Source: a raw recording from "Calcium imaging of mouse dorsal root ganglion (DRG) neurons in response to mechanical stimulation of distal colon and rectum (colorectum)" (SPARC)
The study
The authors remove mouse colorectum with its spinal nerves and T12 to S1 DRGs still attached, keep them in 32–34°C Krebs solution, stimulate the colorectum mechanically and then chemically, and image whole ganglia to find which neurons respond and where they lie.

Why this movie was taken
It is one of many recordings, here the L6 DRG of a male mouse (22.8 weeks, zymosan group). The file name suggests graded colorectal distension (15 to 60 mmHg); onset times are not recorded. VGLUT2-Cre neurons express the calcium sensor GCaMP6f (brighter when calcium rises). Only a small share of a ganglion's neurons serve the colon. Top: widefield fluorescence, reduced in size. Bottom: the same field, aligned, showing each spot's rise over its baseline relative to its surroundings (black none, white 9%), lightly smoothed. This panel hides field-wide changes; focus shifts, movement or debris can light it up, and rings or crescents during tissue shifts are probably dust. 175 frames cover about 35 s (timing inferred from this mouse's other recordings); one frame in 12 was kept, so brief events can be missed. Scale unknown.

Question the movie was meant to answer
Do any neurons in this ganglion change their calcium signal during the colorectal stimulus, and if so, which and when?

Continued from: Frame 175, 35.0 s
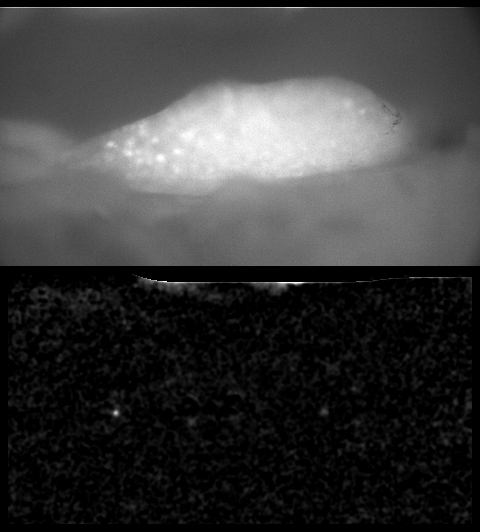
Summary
Neurons of the L6 ganglion carry signals from the periphery, a few of them from the colorectum. Stretch opens channels in their endings, spikes invade the soma, calcium enters and GCaMP6f brightens. Somata receive almost no synapses, so each largely reports its own axon and ending.

The tissue itself reveals the probable stimulus. It was displaced four times, about 5.2 to 10.2, 11.8 to 16.5, 18.2 to 23.1 and 24.7 to 29.6 s, each time farther. Two other distension recordings share this timetable, a shear recording does not, and the published assay uses 5 s steps of 15, 30, 45 and 60 mmHg (PMC6513768). Most of the ganglion showed no clear response. A border neuron was active before the first step, rose further at steps one and two (5.4 to 10.3 s and 12.3 to 15.3 s), and was then essentially silent. A deeper soma rose during step one (7.4 to 10.3 s). A tapered-end neuron rose from 12.7 s, peaked near 15.4 s and faded by 23 s. It rose again near 30.0 s and peaked at 33.8 to 34.4 s. A cell just inside the border rose in the pause at 23.5 to 24.7 s and again near 30.0 to 31.4 s. Its close neighbour fired before step one and subsided as the step developed. Dust, displacement and, in step four, defocus produced most other signals.

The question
Yes, a few neurons changed their calcium signal, but none followed all four steps. In a saline-treated mouse's L6 ganglion, by contrast, three neurons rose with each step and dipped in each pause. Here the border neuron is the best stimulus-linked candidate, because both main rises began as the tissue was pulled. However, it was already active at 0 to 5 s, and the same site was active during mucosal shear. The deeper soma fits step one; dust obscures it in later steps. The blunt-end spot rose at 5.6 to 7.2 s and a blunt-tip spot at 20.1 to 20.9 s; each was brief and is weak evidence. The tapered-end neuron is a convincing active soma, but its strongest rise came after the last step, so it is probably spontaneous or only loosely related to stretch. The cells just inside the border were also most active outside the steps. A faint soma toward the blunt end, raised from about 27 s to the end, was active during shear too. Pressure was not recorded, so the link rests on tissue movement.

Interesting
1. The border neuron answered the two smaller stretches but not the two larger ones, and its second response decayed while the stretch held. Low-threshold muscular afferents in the published assay respond to all four pressures. Its ending may have adapted, or the soma may have blurred, although it was also silent in the focused pauses. Confidence is low to moderate. Repeating one pressure with varied rests, and giving the steps in reverse order, would test this.

2. Several somata were active without stretch, before step one or after step four. Another distension recording and a shear recording from this zymosan-treated mouse also contained somata active before the stimulus. Ongoing firing after inflammation is plausible (PMC11017743 describes it in another ganglion). I am fairly confident of the activity, not of its cause. Long baselines in zymosan and saline mice, then blocking the pelvic nerve, would separate peripheral drive from activity arising in the ganglion.

3. The cell just inside the border twice became clear as stretch ended. It may sense unloading, but in the second case its signal began to grow before release, and refocusing could have unmasked it. Confidence is low. Repeated rapid releases, imaged with a second, calcium-insensitive label to correct for focus, would test this.

